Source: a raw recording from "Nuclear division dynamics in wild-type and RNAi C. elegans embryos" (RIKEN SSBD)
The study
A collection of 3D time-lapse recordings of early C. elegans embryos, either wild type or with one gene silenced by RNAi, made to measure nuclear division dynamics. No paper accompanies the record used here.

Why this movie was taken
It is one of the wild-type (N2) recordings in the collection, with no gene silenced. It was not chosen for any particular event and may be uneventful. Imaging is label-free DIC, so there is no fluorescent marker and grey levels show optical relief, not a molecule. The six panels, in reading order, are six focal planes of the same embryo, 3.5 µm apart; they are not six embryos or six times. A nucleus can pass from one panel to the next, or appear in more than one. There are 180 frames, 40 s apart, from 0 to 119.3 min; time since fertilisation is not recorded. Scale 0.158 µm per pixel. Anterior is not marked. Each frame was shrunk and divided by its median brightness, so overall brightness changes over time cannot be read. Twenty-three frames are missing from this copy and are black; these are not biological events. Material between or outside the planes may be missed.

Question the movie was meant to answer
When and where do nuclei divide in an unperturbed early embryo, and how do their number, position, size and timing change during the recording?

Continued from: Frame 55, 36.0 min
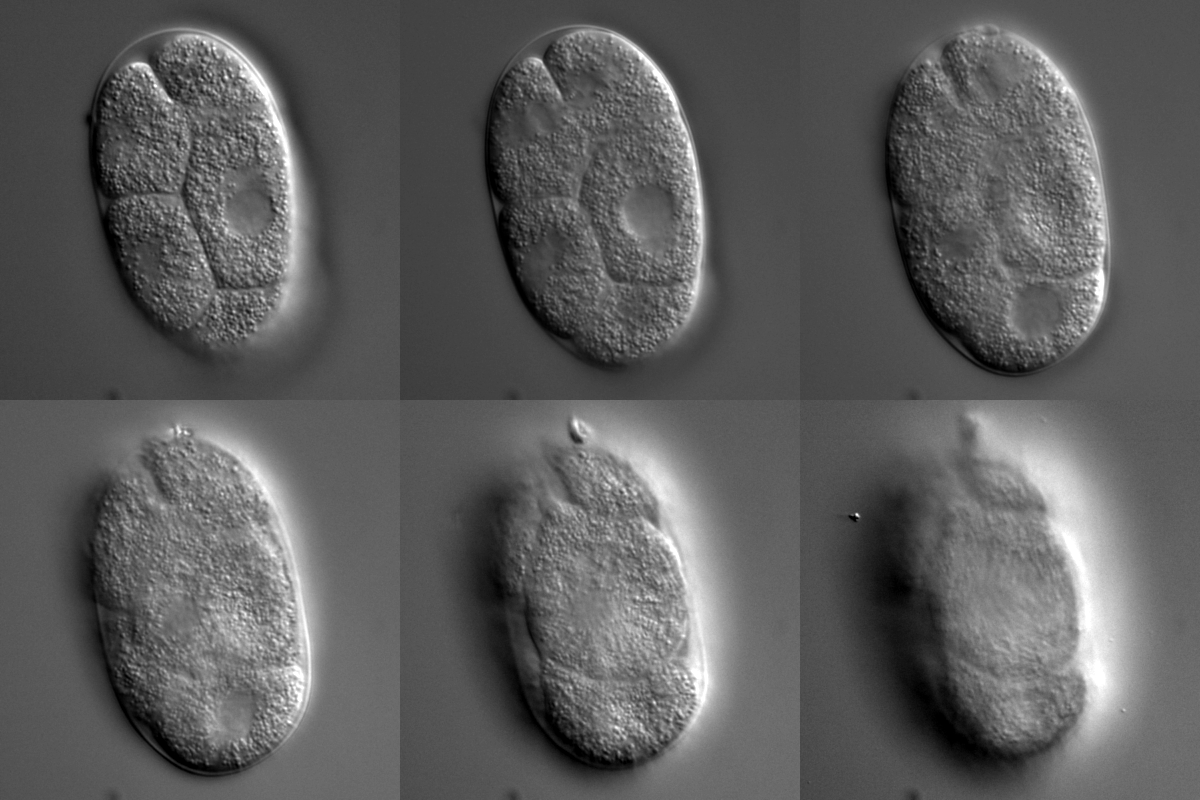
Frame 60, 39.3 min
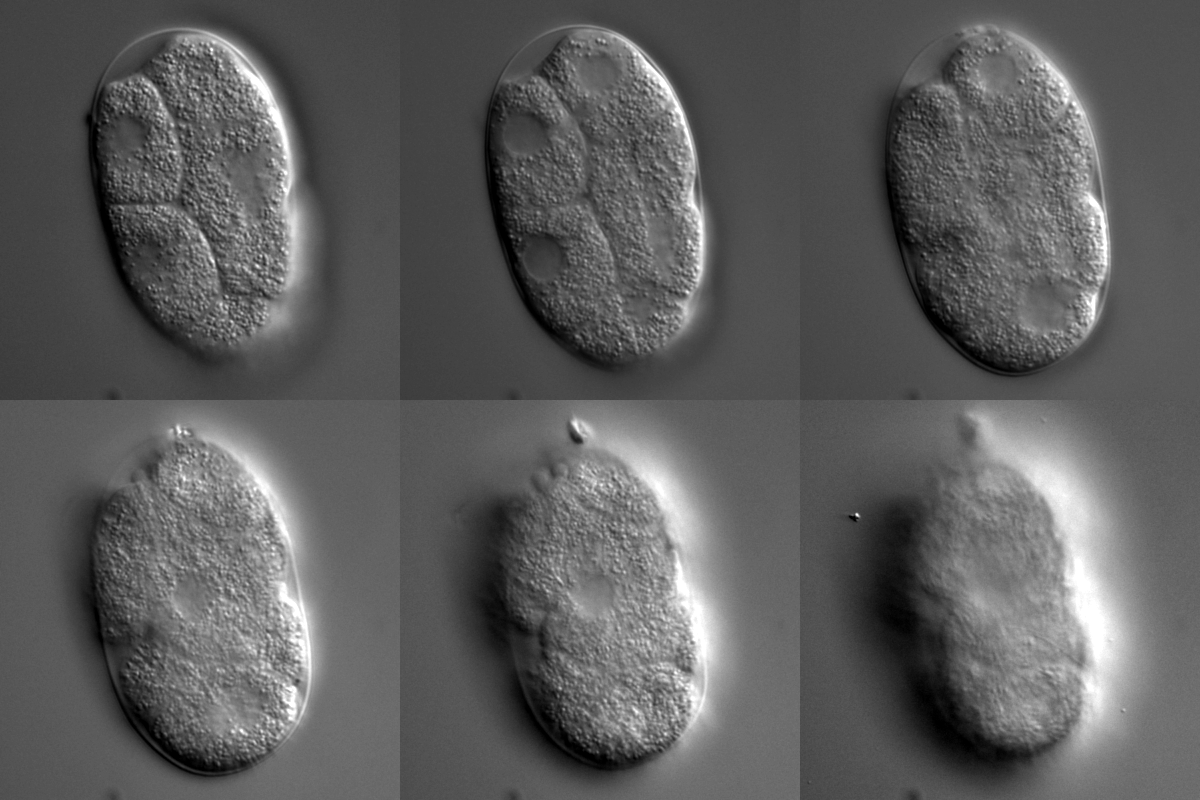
ABp has divided alongside ABa, and EMS is now in anaphase or beginning cytokinesis while P2 lags. Smooth discs of about 6 µm reform in both ABa daughters between 36.7 and 38.0 min. Two more mark the ABp daughters, one shallow on the flank and one in the deeper middle planes, supporting a spindle that ran mainly through depth. Four AB cells plus EMS and P2 make six.

EMS's round nucleus shrinks and loses its crisp outline from 36.7 to 37.3 min, becoming a clearing elongated along the embryo's long axis by 38.0 min. The envelope therefore probably broke down about 4 min after AB's. By 39.3 min, granule-poor regions lie toward its anterior and posterior ends, and a new notch indents its outer surface midway, probably the furrow separating MS from E. As EMS furrows, the cell group rolls back the other way, so rolling is not confined to AB divisions. In other work, Wnt and Src signalling from P2 orients this spindle and specifies E as gut.

P2's nucleus still excludes granules, though its edge has softened, perhaps in prophase.

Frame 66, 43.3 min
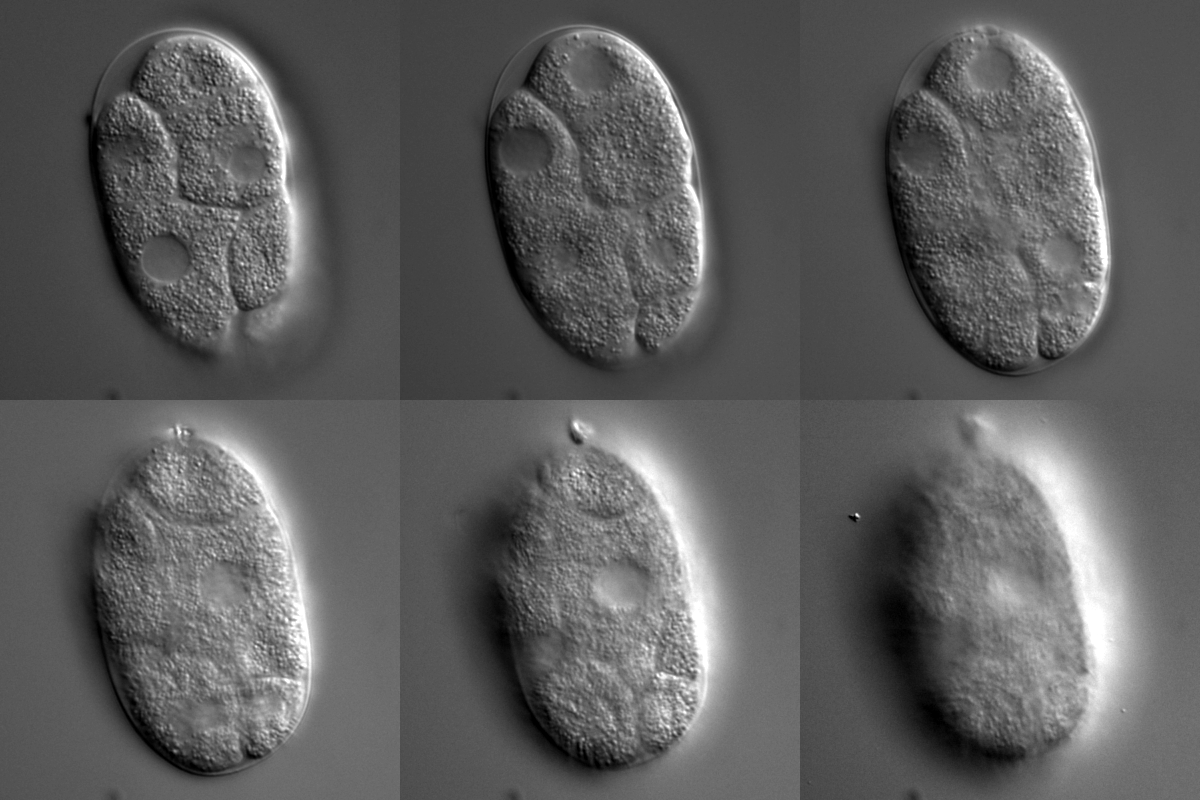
EMS completes its division into MS, anteriorly, and E, posteriorly, and P2 follows into cytokinesis, taking the embryo toward eight cells. EMS's notch cuts into a boundary by 40.0 to 40.7 min, confirming the furrow suspected earlier. Both daughters then rebuild nuclei, distinct by about 42.7 min in MS and 43.3 min in E, each roughly 5 µm.

P2's nucleus gives way to a poorly bounded, elongated clearing by 40.7 to 41.3 min, implying envelope breakdown. A notch appears near the posterior pole at 42.0 to 42.7 min and is a deep cleft by 43.3 min, so P2 furrows about 3 min after EMS. The smaller product, beside E, is probably P3, and the larger, dorsal one C. In other work, P2 reverses its polarity, keeping the germline daughter against the gut precursor.

The cell group rolls again as P2 furrows, opposite to its turn during EMS division. The four AB nuclei have swollen to about 7 to 7.5 µm and stay intact, so these cells are in interphase or early prophase.

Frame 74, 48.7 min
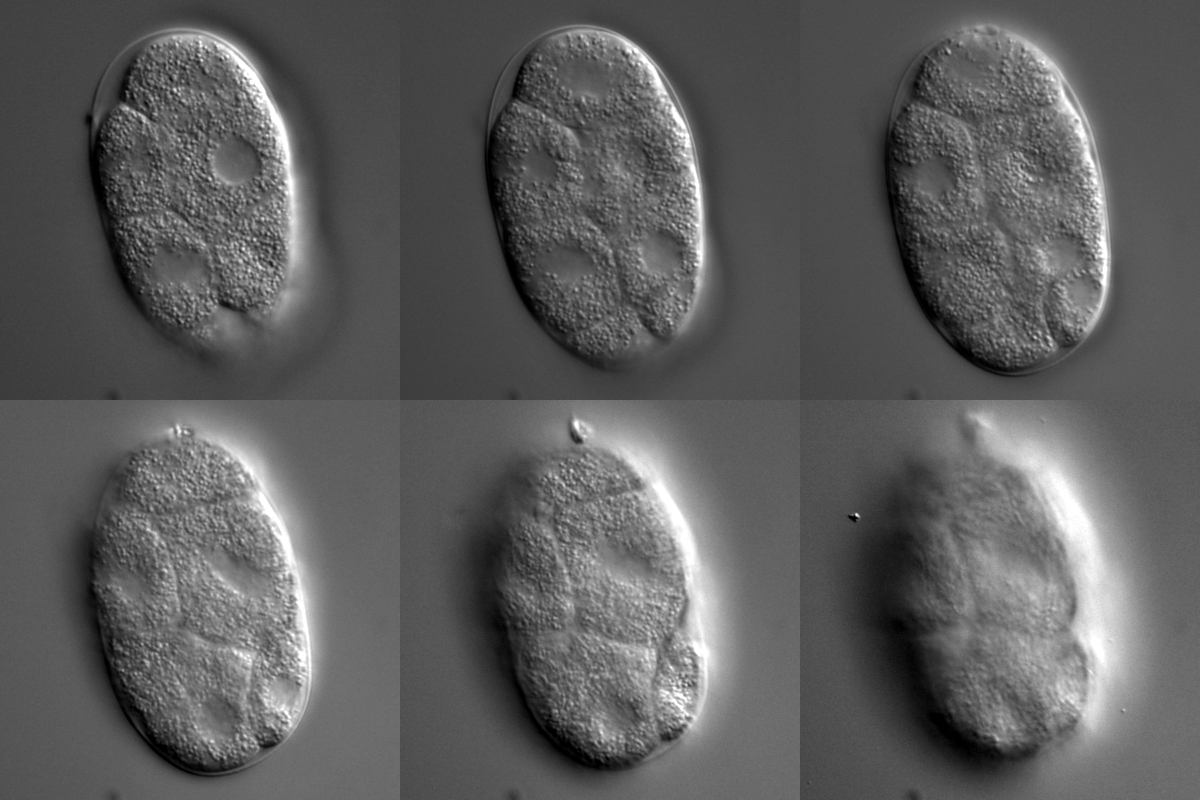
All four AB granddaughters are entering mitosis together, while the EMS and P2 daughters remain in interphase. The deep ABp daughter's crisp nucleus softens at 46.7 min and is an elongated, poorly bounded clearing by 48.0 min, so its envelope has probably broken down. The anterior ABa daughter and shallow ABp daughter blur by 48.7 min; the other ABa daughter has an irregular nuclear margin and may be slightly behind. No new furrow is visible. AB-lineage nuclei lost their outlines near 19, 33 and now 48 min, giving a steady cycle of about 14 to 15 min.

P2's division is complete enough for both daughters to rebuild nuclei from about 44.7 min, making eight cells. P3's nucleus reaches only about 4 to 4.5 µm, in keeping with its small cell. MS's has grown to about 6 to 6.5 µm and, like E's, stays intact.

P3 withdraws from the shallow planes and rounds against E, while C forms a straighter contact with the deep ABp daughter, probably through adhesion and cortical tension.

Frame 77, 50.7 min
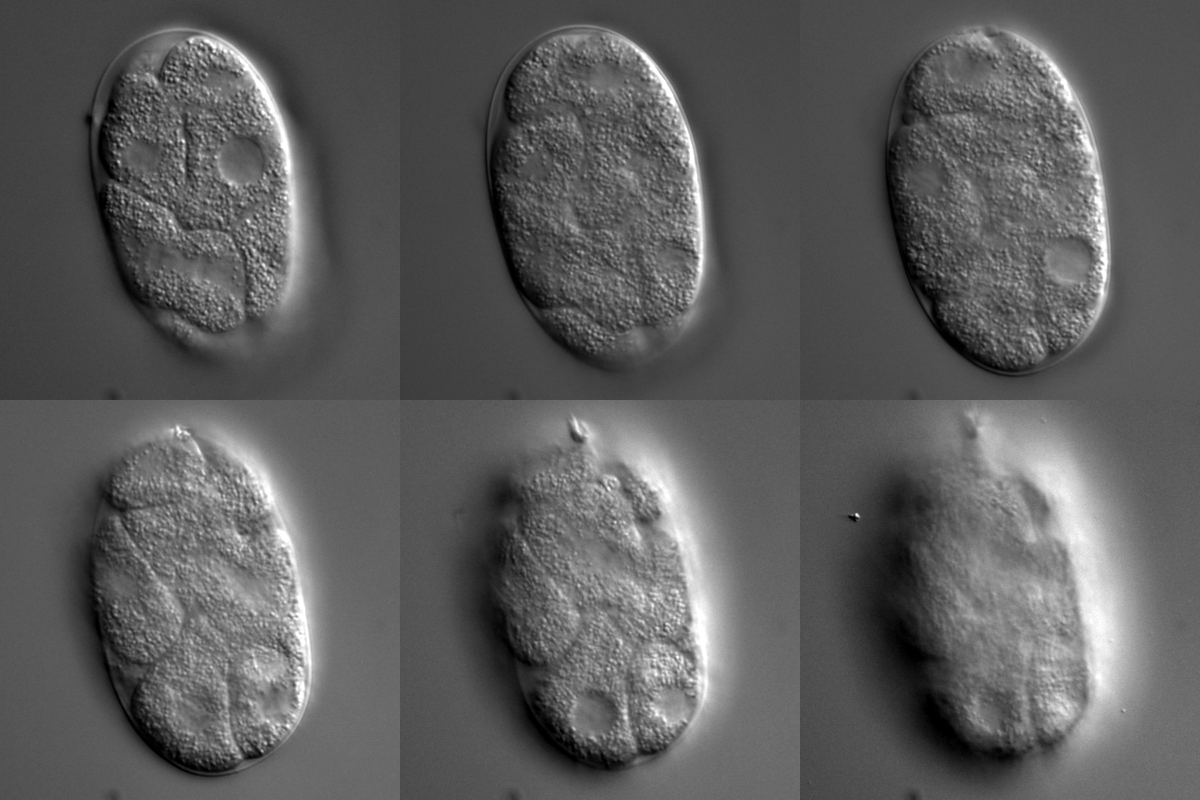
The AB granddaughters advance through mitosis, probably reaching anaphase with furrowing starting in at least one, while MS, E, C and P3 keep intact interphase nuclei. The shallow ABp daughter's blurred nucleus becomes a broad clearing elongated across its cell, consistent with a spindle. In the anterior ABa daughter, surface clefts appear in both shallow and deep planes by 50.7 min, so cytokinesis is probably beginning, although complete separation is not resolved. The other ABa daughter still has clear areas at several depths, which could reflect a spindle running partly through depth.

The cell group also rolls about its long axis. E's nucleus, P3 and C's nucleus move into deeper planes as the flanking ABa daughter comes up toward MS; superficial cells and C shift in opposite directions, which favours rolling over isolated nuclear migration. Four AB spindles elongating within a confined eggshell probably supply the force, as suggested for the previous AB round. AB's lead over the EMS and P2 descendants persists.

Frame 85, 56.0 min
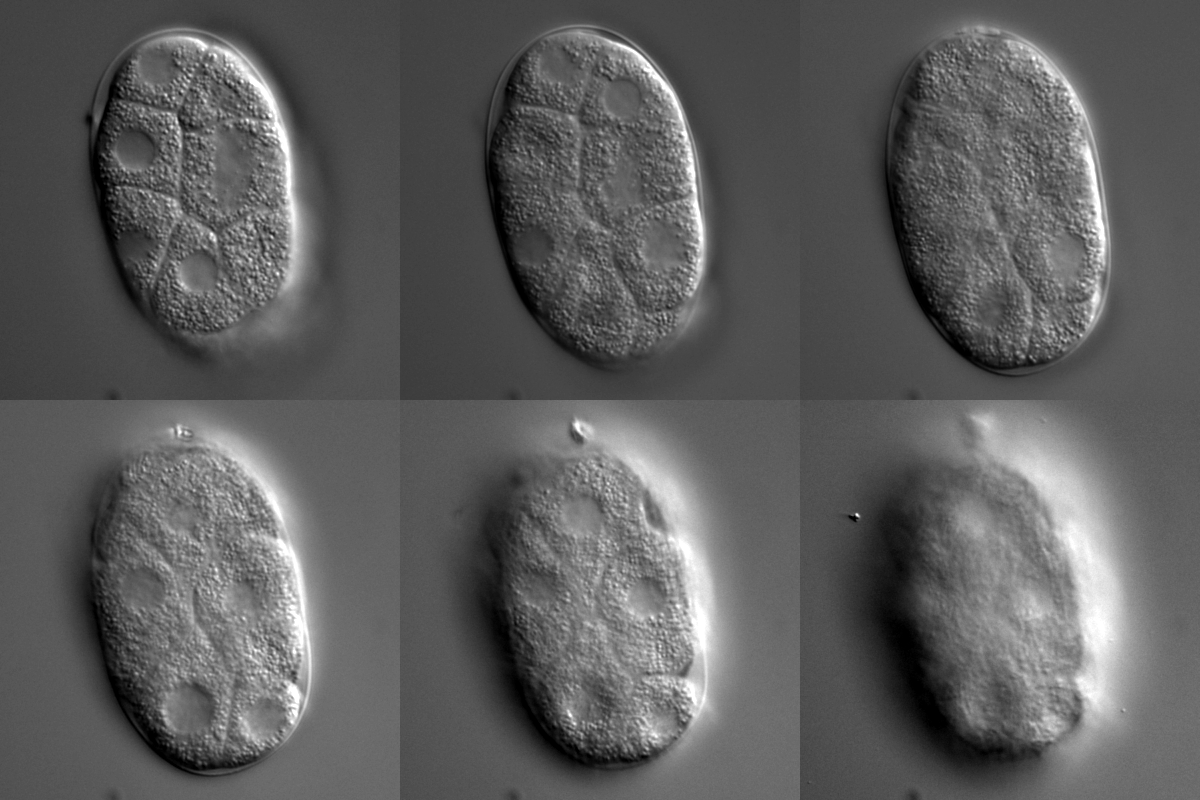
The AB lineage has completed its third division round, taking the embryo from eight to twelve cells, and MS has now entered mitosis. Furrows separate AB daughters at the anterior end and on the shallow flank by 52.7 min. Small nuclei appear there and in the deeper planes, then swell to about 5 to 6 µm. By 56.0 min eight AB nuclei can be picked out across the planes, so all four divisions ran nearly in step.

MS's nucleus stays round through 54.0 min, but by 55.3 min it is a poorly bounded clearing lengthening along the embryo's axis, implying envelope breakdown and spindle assembly, 6 to 7 min behind AB. E, its sister, still has an intact nucleus, as do C and P3, so the lineages remain staggered.

The two shallow ABp daughters begin side by side, then their boundary turns oblique as one slides posteriorly, while E's nucleus rises into a shallower plane. Post-mitotic spreading and packing inside the eggshell probably drive these shifts.

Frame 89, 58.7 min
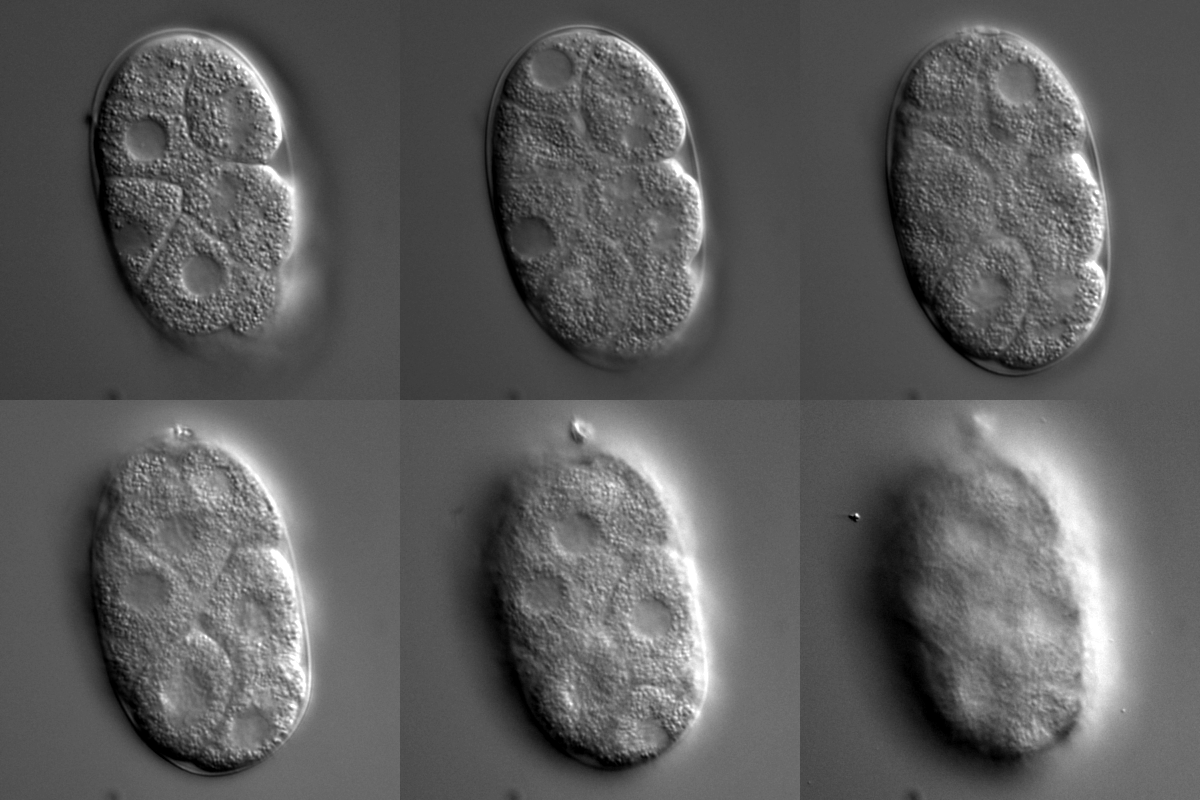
MS divides along the embryo's long axis into MSa, anteriorly, and MSp, next to E, bringing the count to about thirteen cells. Its elongated clearing and a shallow surface notch at 56.7 min are consistent with anaphase. By 58.0 min a deep furrow separates the daughters in the shallow planes, and small, faint clearings on both sides by 58.7 min are probably reforming nuclei. MSa reaches forward as two anterior AB nuclei shift one plane deeper, so MS elongation in the tight eggshell probably pushes its neighbours inward.

E follows its sister: its nucleus, still distinct at 56.7 min, has become a vague clearing by 58.0 to 58.7 min, suggesting envelope breakdown about 2 to 3 min after MS. C now has a rounder outline and a softer nuclear edge, probably in late prophase or early mitosis as cortical tension rises. AB nuclei remain crisp, about 6 µm across, and P3 appears to be in interphase, so the stagger between lineages continues.

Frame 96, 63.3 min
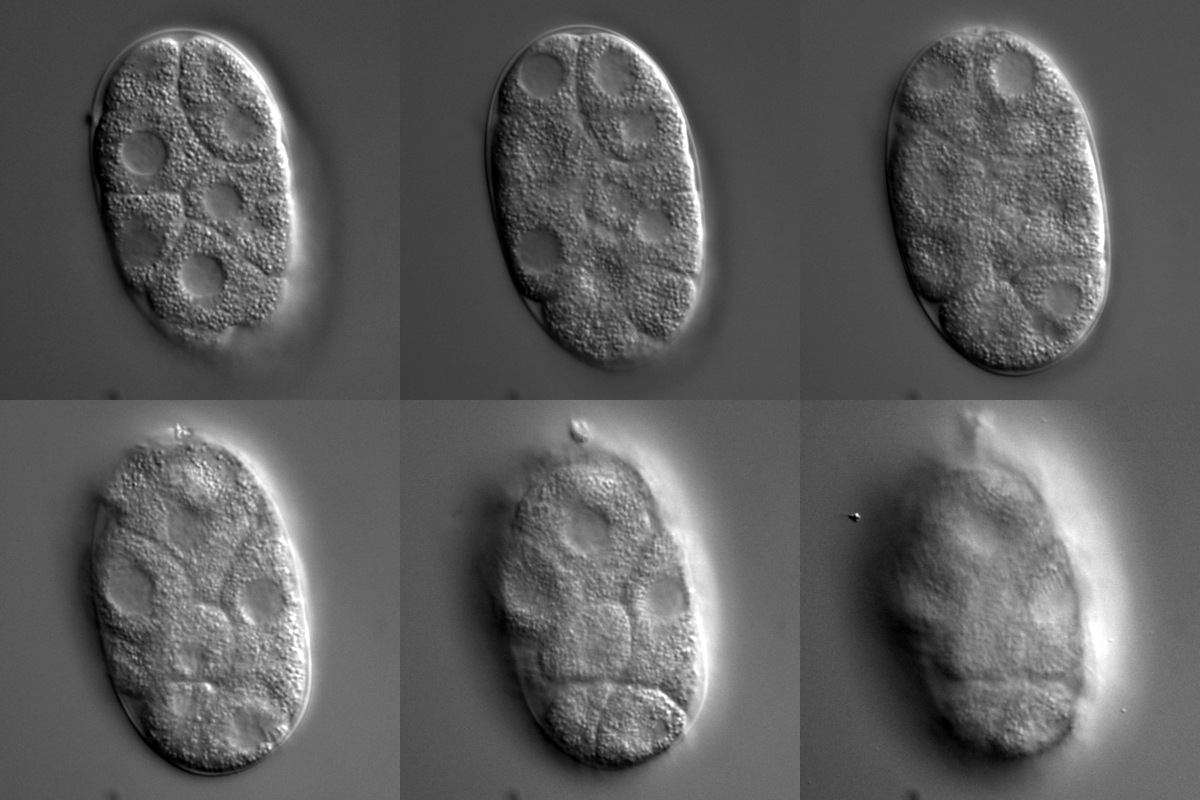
C is now in cytokinesis, and E has divided ahead of it, bringing the embryo to about fifteen cells as C completes. A furrow crosses E by 59.3 to 60.0 min, and small clearings appear on both sides: the anterior one, beside MSp, is probably Ea's nucleus and the one a plane deeper toward the posterior is probably Ep's. C's softened nucleus becomes a poorly bounded clearing by 60.0 min. By 62.6 to 63.3 min a sharp boundary crosses the posterior middle and deep planes, with granule-poor regions on both sides but no crisp nuclei. C is therefore splitting along the embryo's long axis, probably into Ca anteriorly and Cp beside P3, some 4 to 5 min after MS. P3 keeps an intact nucleus, so the germline precursor still lags.

MSa and MSp rebuild round nuclei by 62.0 min. The surface clefts around the MS and E descendants fill as cells spread and adhere after division. Neighbouring AB nuclei shift one plane shallower. All visible AB nuclei remain intact about 15 min after the last breakdown, so this AB cycle is at least slightly longer.

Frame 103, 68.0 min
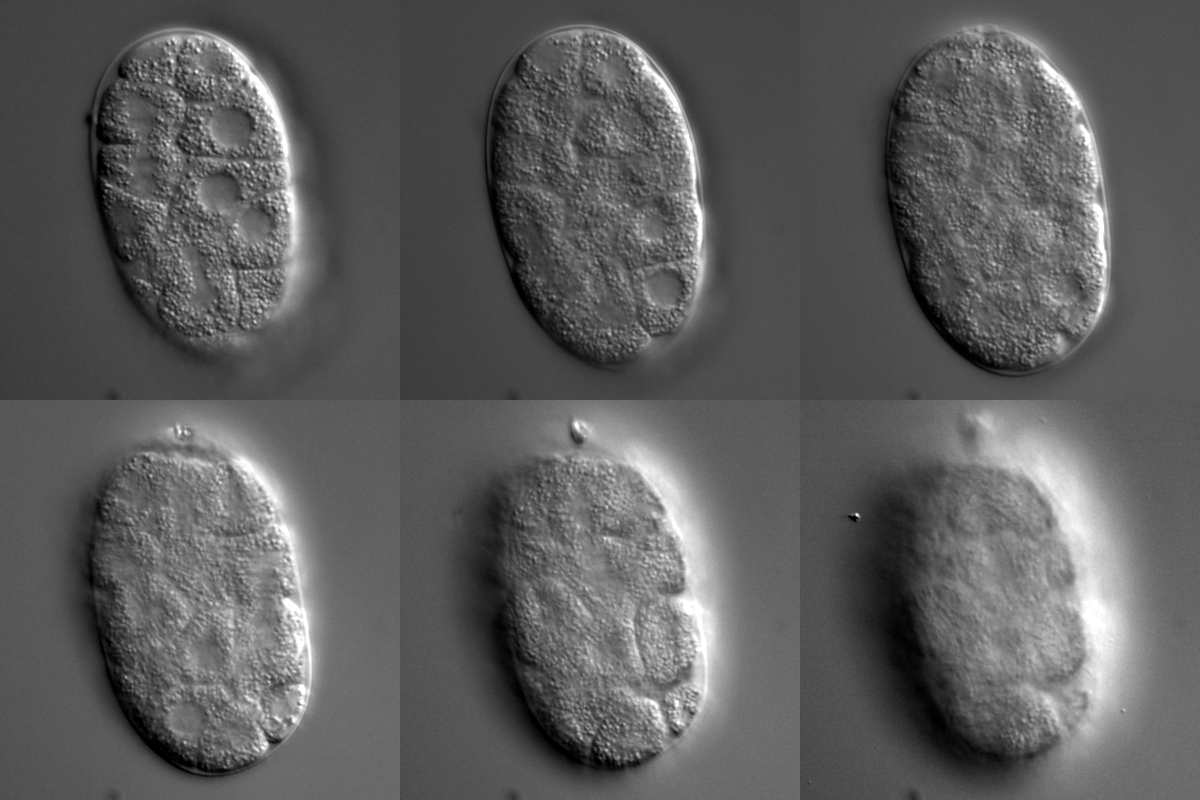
The eight AB cells enter mitosis almost together, and P3 probably divides alongside them. The shallow flank nucleus softens first, around 64 to 65 min. The anterior and deeper flank nuclei still show at 65.3 min but fade by 66.6 min, implying envelope breakdown within 2 to 3 min across the lineage. At 68.0 min elongated clearings and clefts along both flanks indicate anaphase and early cytokinesis, though not every furrow is resolved. Breakdown comes about 17 min after the last AB round, so the cycle has lengthened from 14 to 15 min.

MSa, MSp and Ea, beside them, keep crisp nuclei. Ep's nucleus, just posterior, rises one plane as neighbours round up and divide. Ca and Cp appear to have rebuilt nuclei on either side of their boundary.

P3's nucleus elongates and is no longer distinct by 66.6 min, and a cleft sets off a small cell at its outer, ventral edge, against Ep, by 68.0 min. This is probably P4 separating from D, keeping the germline precursor small and next to the gut lineage.

